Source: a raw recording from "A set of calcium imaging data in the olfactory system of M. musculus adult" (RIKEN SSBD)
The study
The authors used in vivo two-photon GCaMP imaging at several levels of the mouse olfactory system to compare activity during nasal airflow (natural breathing, artificial sniffing or continuous flow) and during odors at several dilutions.

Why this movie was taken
It is one trial of many in a series on mechanosensory (airflow) responses, here of olfactory sensory neuron cell bodies in the olfactory epithelium (site inferred from the folder name 'OE_odor'). GCaMP (variant not recorded) brightens when calcium rises. Artificial sniffing, one cycle per 0.6 s (inferred), then probably an unnamed odor; stimulus times are not recorded, and onset at about 49 s is only inferred from other sampled trials in the series. Both panels show the same 509 x 24 µm strip, 0.66 µm per pixel. Top: fluorescence, gray. Bottom: dF/F against the mean of 42-47 s; black no change, red +18%, yellow +48%, white +90% or more, blue -15%, cyan -30%. There are 282 frames, 0.106 s apart, each the mean of 3 scans, from 30.0 to 59.8 s of a 60 s recording. The dF/F panel is blurred (3 µm); there is no motion or bleaching correction, and airflow may move the tissue. The trial was not chosen for its content and may be uneventful.

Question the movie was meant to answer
Does calcium in the sensory neuron cell bodies change during artificial sniffing or around the presumed odor period, and if so where, when and in which direction?

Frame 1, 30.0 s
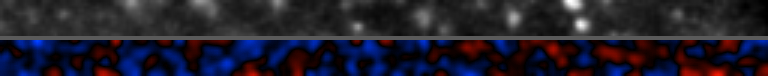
The strip crosses the olfactory epithelium, where the cell bodies of olfactory sensory neurons lie packed below the mucus-covered surface. Each mature neuron generally expresses one odorant receptor, so neighbours can differ in tuning. From other work, odorants bind receptors on the cilia and raise cAMP through Golf and adenylyl cyclase III. Cyclic nucleotide-gated channels then admit calcium, chloride efflux adds to the depolarization, and spikes open voltage-gated calcium channels in the soma, where GCaMP can report the activity. Some of these neurons also respond to airflow pressure, apparently through the same cAMP cascade. The trial therefore asks whether sniffing alone moves somatic calcium, and whether a presumed odor near 49 s adds to it.

At this moment the neurons show no clear coordinated response. A few rounded somata, including an especially bright close pair, stand out from dim neighbours. That may reflect more GCaMP, higher resting calcium or better focus, and brightness alone does not mean firing. Relative to the later 42-47 s reference, small rises and falls of mostly under 20% are intermingled and do not pick out the bright cells. This looks like noise, perhaps with slight tissue displacement, and one frame cannot reveal a sniff rhythm.

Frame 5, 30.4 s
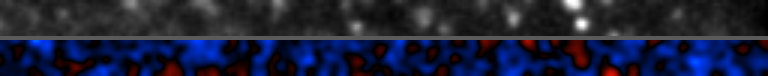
The sensory neurons show no convincing calcium response over these 0.4 s, about two-thirds of one inferred sniff cycle. Most small rises and falls along the strip change place and often sign within about 0.1 s. Somatic calcium generally takes hundreds of milliseconds or longer to clear, and GCaMP adds its own lag, so flicker this fast is more likely photon noise than neurons switching on and off.

By the end, however, the tissue changes in a more organized way. The dim tissue between the somata loses about 4% of its signal, while the lower cell of the bright pair and another compact bright soma each gain several percent. A shared calcium drop would be surprising in neurons with different receptors, although airflow could act on many at once. Bright bodies gaining while their surroundings lose is more like a focus shift that brings those somata into sharper view, as could happen if moving air nudges the epithelium. Only recurrence at the sniff period would favour a link to airflow, and even that could reflect motion.

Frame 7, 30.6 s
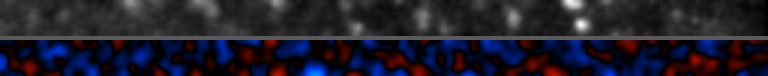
The sensory neurons still show no sustained calcium response. The slight drop shared along the dim tissue at 30.4 s largely recovers within about 0.2 s, and over the same 0.2 s the lower cell of the bright pair falls from about 8% above reference to about 6% below it. Another compact bright soma rises and falls with it.

An 8% rise that reverses within one or two frames is faster than somatic calcium, reported with GCaMP's lag, would normally clear. The opposite signs of bright somata and their surroundings also fit poorly with a shared rise in firing. A brief focus shift, in which the somata move into and out of the optical plane, is the better reading. About one inferred sniff cycle has now passed since 30.0 s, so a single swing and return would fit airflow nudging the tissue, but one cycle cannot establish a rhythm.

A deeper decrease in dim tissue at the strip's edge appears only at 30.6 s and does not exceed the surrounding flicker convincingly enough to count as neuronal activity.

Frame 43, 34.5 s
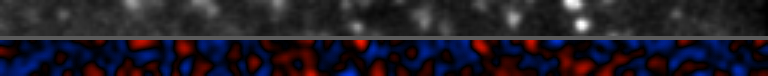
The sniff rhythm now shows in the epithelium, but probably as tissue movement rather than calcium entering neurons. Over nearly seven cycles, the lower soma of the bright pair swings about 7% up and down every 0.60 s, and another compact bright soma follows it closely. The dim tissue moves the opposite way by nearly 2%, and a broader soma farther along the strip by about 5%.

Airflow-driven firing could recur at this period, but it should raise calcium rather than brighten some bodies exactly as others and the tissue between them dim. The falls also take only 0.1-0.2 s, fast for somatic calcium seen through GCaMP's lag. Each sniff probably shifts the epithelium slightly in depth, sharpening cells on one side of the focal plane while blurring those on the other. A small calcium component inside this swing cannot be excluded.

No response builds from one sniff to the next, which argues against a large, accumulating airflow response. If sniffing also continues through 42-47 s, a constant sniff-driven elevation would be part of the reference and would not appear as a change.

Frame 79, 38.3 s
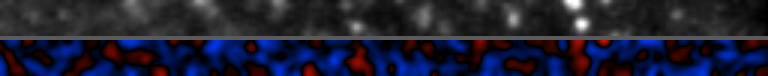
The bright pair's lower neuron keeps swinging with the sniffs rather than firing a separate burst. Its soma touches about 17% above reference at 37.0 s, but is about 7% below it only 0.2 s later and above it again at 37.6 s. Such alternation is far too quick for a calcium elevation lasting seconds. Averaged over whole sniff cycles, the soma stays within about 3% of reference through this interval. The dim tissue around it again falls as the soma rises, so the epithelium rocking through the focal plane remains the best explanation, with the 37.0 s peak one of its larger excursions plus noise.

A dimmer compact soma farther along the strip rises and falls in step with it. Neurons with different receptors could both be driven by airflow, but their common rhythm with opposite change in the neighbouring tissue does not require any calcium change. No cell shows a rise that outlasts a sniff. The dim tissue runs about 1% below the later reference, so bleaching is not inflating these early values.

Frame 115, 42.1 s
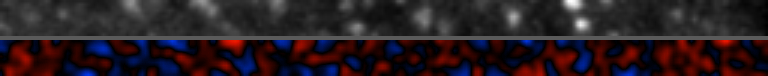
The sensory neurons remain without a calcium response that outlasts a sniff. The lower neuron of the bright pair still swings about 7% up and down with each cycle, and its average over whole cycles drifts by only about 3% between 38.3 and 42.1 s. That leaves no two-second rise and fall for a bout of firing and calcium clearance to explain.

The compact soma farther along keeps the same rhythm, and the dim tissue keeps moving oppositely. At 42.1 s the bright bodies look soft and the tissue between them slightly raised, as expected when the sniff carries the somata away from the focal plane. The stability of this swing over the cycles suggests a regular mechanical push from the artificial airflow, although the movie does not record the airflow itself.

No neuron shows a convincing new response. The stronger rise at the strip's edge at 42.1 s appears once, away from any clear soma. The reference period has now begun, so these deviations are measured against an average that includes them.

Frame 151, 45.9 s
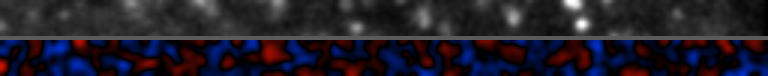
The sensory neurons hold a stable resting calcium level through most of the reference period. Averaged over whole sniff cycles, the lower neuron of the bright pair stays within about 1% of reference, and the dimmer somata are similarly flat. Within each cycle the same mechanical signature continues. The bright compact bodies rise and fall by about 6-7% every 0.60 s, and the dim tissue between them changes the other way.

The softening at 42.1 s and crisper somata by 42.7 s are thus ordinary phases of this swing, not a separate event. Because the reference averages several cycles, the rhythm itself barely biases it.

These frames form their own baseline, so an average change near zero is built in, and a steady airflow-driven elevation would stay hidden. They do show how large the background is. Single views fluctuate mostly under 20%, but averaging over cycles reduces this to a few percent, so any presumed odor response must outlast a sniff cycle on an identifiable site.

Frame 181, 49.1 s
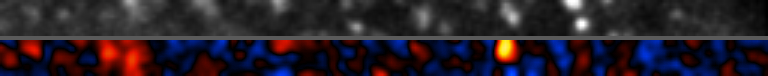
One sensory neuron now shows the first convincing calcium rise of the trial. A previously dim cell body, touching the moderately bright soma next to the close pair, begins to brighten at about 48.4 s, reaches about 20% by 48.7 s and about 60% above reference at 49.1 s. It becomes visible in the raw GCaMP signal as an extension of its neighbour. Displacement explains it poorly, because the rise is steady through the sniff swing, the neighbouring soma does not change and the bright pair does not shift.

Farther along the strip, two spots in a patch of dim tissue start to rise at about 48.6-48.9 s and approach 25% by 49.1 s, perhaps weakly labelled or out-of-focus neurons. A soma between the two sites has gained about 10%.

The timing fits the presumed odor onset, and so does the selectivity: most somata, including the pair, stay unchanged, as expected if only some receptors bind the odorant. The same neuron starts to rise within about 0.2 s of this time in two other trials of the series, so a chance spontaneous burst is unlikely. The sniff-driven tissue swing does not visibly change, which gives no sign of altered airflow. Spike-driven calcium entry is the probable source.

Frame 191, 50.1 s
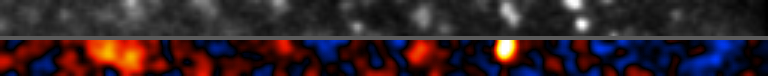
The responding sensory neuron is still accumulating calcium: its soma climbs from about 60% at 49.1 s to the scale's 90% limit by about 49.7 s, and its raw signal keeps rising after that. It remains a distinct cell body against its neighbour. The bright pair and dim tissue go on swinging oppositely with each sniff, including the softening near 49.3 s, yet this neuron climbs straight through, which further argues against displacement. A climb outlasting a sniff cycle suggests repeated or sustained firing that loads calcium faster than the soma clears it, smoothed by GCaMP's lag.

The patch persists and strengthens to about 40% at both of its centres. It is about 35 µm wide, enough for several somata, probably dim or out-of-focus neurons. Weaker rises also persist elsewhere: about 22% beside a moderately bright soma between these sites, appearing roughly a second later than the strongest neuron, and 10-17% at several sites around and beyond the patch. The same weak sites rise in two other trials, so they are probably real, less strongly driven neurons.

The bright pair shows no lasting change, and the far end merely flickers. Selective recruitment within about a second favours the presumed odor, but cannot identify the stimulus.

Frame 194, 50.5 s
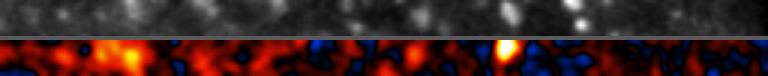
The responding sensory neuron holds its calcium at or above about 90% over reference in every frame. The dF/F scale saturates there, but the raw GCaMP signal is still climbing, more slowly than at onset, as expected if calcium entry still slightly exceeds clearance. It remains a distinct body against its neighbour.

The patch resolves into two centres about 15 µm apart, roughly 35-50% above reference. One follows a faint, elongated structure in the raw view, so at least two neurons or small groups probably respond rather than one diffuse source. The weaker candidate between the sites persists at about 25% on one side of its soma, without a matching drop opposite, which makes a real response more likely.

Slight rises also spread through dim tissue around the patch by 50.5 s. Part of this is the sniff swing, which lifts dim tissue as compact somata soften. Several spots nevertheless stay about 15-20% high when the swing is averaged out, so more weakly activated neurons probably contribute. The bright pair stays unresponsive, and the far end's change from decrease to slight increase follows the same swing.

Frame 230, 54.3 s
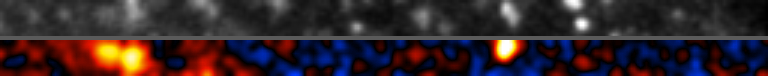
The strongly responding sensory neurons hold raised calcium for nearly four more seconds instead of firing one brief burst. The neuron beside the bright pair stays at the dF/F limit, but its raw GCaMP signal shows a broad peak at about 51-53.5 s and has slipped by roughly a tenth by 54.3 s. The patch's two centres grow more slowly, reaching about 50% near 52 s and about 70% near 52.5 s, then ease only slightly. Persistence across about six sniff cycles suggests continued receptor drive, with spikes replenishing somatic calcium about as fast as it is cleared. Slow clearance and GCaMP's lag could prolong the signal, so it does not show how much firing has adapted.

The weaker candidate between these sites peaks near 22-25% and declines to about 15% by 54.3 s, the earliest to wane, perhaps because its receptor is more weakly driven. Several other sites around and beyond the patch hold about 12-20%, while the far half of the strip stays near zero. Recruitment is therefore broader than the three strong sites but still selective. The bright pair's lower soma gains about 5% when averaged over cycles, less than its own sniff swing, so it is no clear responder.

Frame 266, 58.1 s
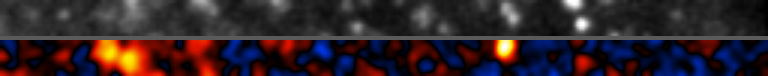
The strongly responding sensory neurons keep their calcium high, but the response is now clearly easing. The neuron beside the bright pair comes off the dF/F limit from about 56 s, and its raw GCaMP rise has fallen to roughly 60% of its maximum by 58.1 s. The patch's centres slip from about 65% and 47% to about 45% and 40%, and the weaker candidate drops below 10%. Slower firing as transduction adapts, or a falling stimulus, could let calcium clearance gain on entry. Bleaching or slow focus drift explains it poorly, because unresponsive somata elsewhere in the strip stay within about 2% of reference. No abrupt offset is seen.

The lower neuron of the bright pair averages about 6% high here, but within each sniff it still swings from several percent below reference to 15-20% above. This small shift resembles slow settling of the tissue as much as weak recruitment, and the soma is too bright in the raw view to check.

The dim tissue beyond the patch fluctuates from frame to frame, yet several sites there average 10-16%. These probably remain weakly responding neurons or processes.

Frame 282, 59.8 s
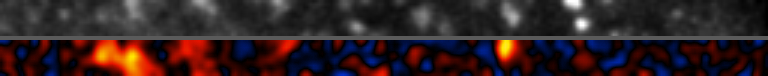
The selectively responding sensory neurons still hold raised calcium as the recording ends, at roughly half to two-thirds of their peak rise. The neuron beside the bright pair fluctuates around 60% above reference, with about half of its maximal raw rise remaining, and the patch's two centres average 35-40%. The weaker candidate has nearly gone, at about 7%, while several weak sites keep about 10-15%. Adaptation or waning stimulus could let clearance outpace entry, but no return to baseline is seen.

The lower neuron of the bright pair still rises and falls with each sniff as the dim tissue does the reverse. The tissue movement is therefore unchanged, and it cannot produce responses lasting about ten seconds. A small site about 18 µm from the strongest responder has slid slowly to about 7% below reference. It falls similarly in two other trials, but the change is too small and slow to call neuronal suppression.

Overall, the only sniff-locked signal was a 0.60 s swing of opposite sign in different cells, best explained by movement. Selected neurons then rose from about 48.4 s, at the same time as in the other trials. The timing favours odor, but cannot prove it.

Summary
Olfactory sensory neurons convert receptor binding into a cAMP signal that opens cyclic nucleotide-gated channels. Depolarization and spiking then probably bring calcium into the soma, where GCaMP reports it. Some of these neurons also respond to airflow pressure, through Golf and adenylyl cyclase III (reviewed in PMC7198493).

From 30 to about 48 s no soma's calcium rose for longer than a sniff. Compact bright somata swung about 6-7% up and down every 0.60 s, while dim tissue and a broader soma moved the opposite way. These quick, opposed changes point to the epithelium shifting through focus with each sniff.

From about 48.4 s a previously dim neuron beside the bright pair accumulated calcium. It reached about 60% above reference at 49.1 s and 90% by 49.7 s, and its raw signal peaked at about 52-53 s. Two centres in a distant patch rose more slowly, to about 50% and 70% near 52.5 s, and several weaker sites gained 10-25%. Most somata did not respond, as expected if only some receptors were engaged. By 59.8 s the strongest neuron had lost about half of its rise and the patch about a third to two-fifths, with no return to baseline.

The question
The movie answers it partly. Artificial sniffing produced a regular sniff-locked fluorescence change (34.5 and 45.9 s), but its opposite sign in different cells and its speed fit movement better than calcium. Weak sniff-locked calcium changes inside it are not excluded, and a steady sniff-driven elevation would be hidden in the 42-47 s reference.

Around the presumed odor period calcium clearly rose, from about 48.4 s to the end, in one neuron near the bright pair, at two centres in a distant patch and more weakly at several other sites (49.1, 50.5 and 59.8 s). No convincing neuronal decrease occurred; one small site drifted about 7% down. The same sites rose at nearly the same time in two other trials, which makes spontaneous activity unlikely, and the sniff-driven movement did not change. Without a stimulus record or a no-odor trial, odor is the probable cause, not a proven one.

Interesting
1. The strongest responder was dim at rest, while the bright pair gave no convincing response. Resting brightness may reflect GCaMP load, resting calcium or cell health more than receptor tuning. I am confident of the mismatch here, which recurs in two other trials, but not of its cause. Testing many odors, then a saturating stimulus such as forskolin, would show whether the bright cells can respond.

2. The response lasted over ten seconds and eased gradually, at different rates: the weak candidate lost about three-quarters of its rise, the strongest neuron about half and the patch less. Adaptation, a falling stimulus and slow calcium clearance could each contribute. In the bulb, input from these neurons is weaker for minutes after a 30 s odor, apparently through peripheral adaptation (PMC4585128). I am confident of the decline, since unresponsive somata stayed flat, but unsure of its cause. Recordings extended past a known odor offset, with electrical recording of spikes, would separate these.

3. The patch's two centres lay about 15 µm apart and stayed active together. They may share a receptor, have different receptors for one odorant, or lie where stimulus access is better. This is a tentative idea, since dim cells and sniff-driven focus shifts blur their borders. Repeated trials across concentrations, a volumetric scan and receptor identification in the same cells would test it.

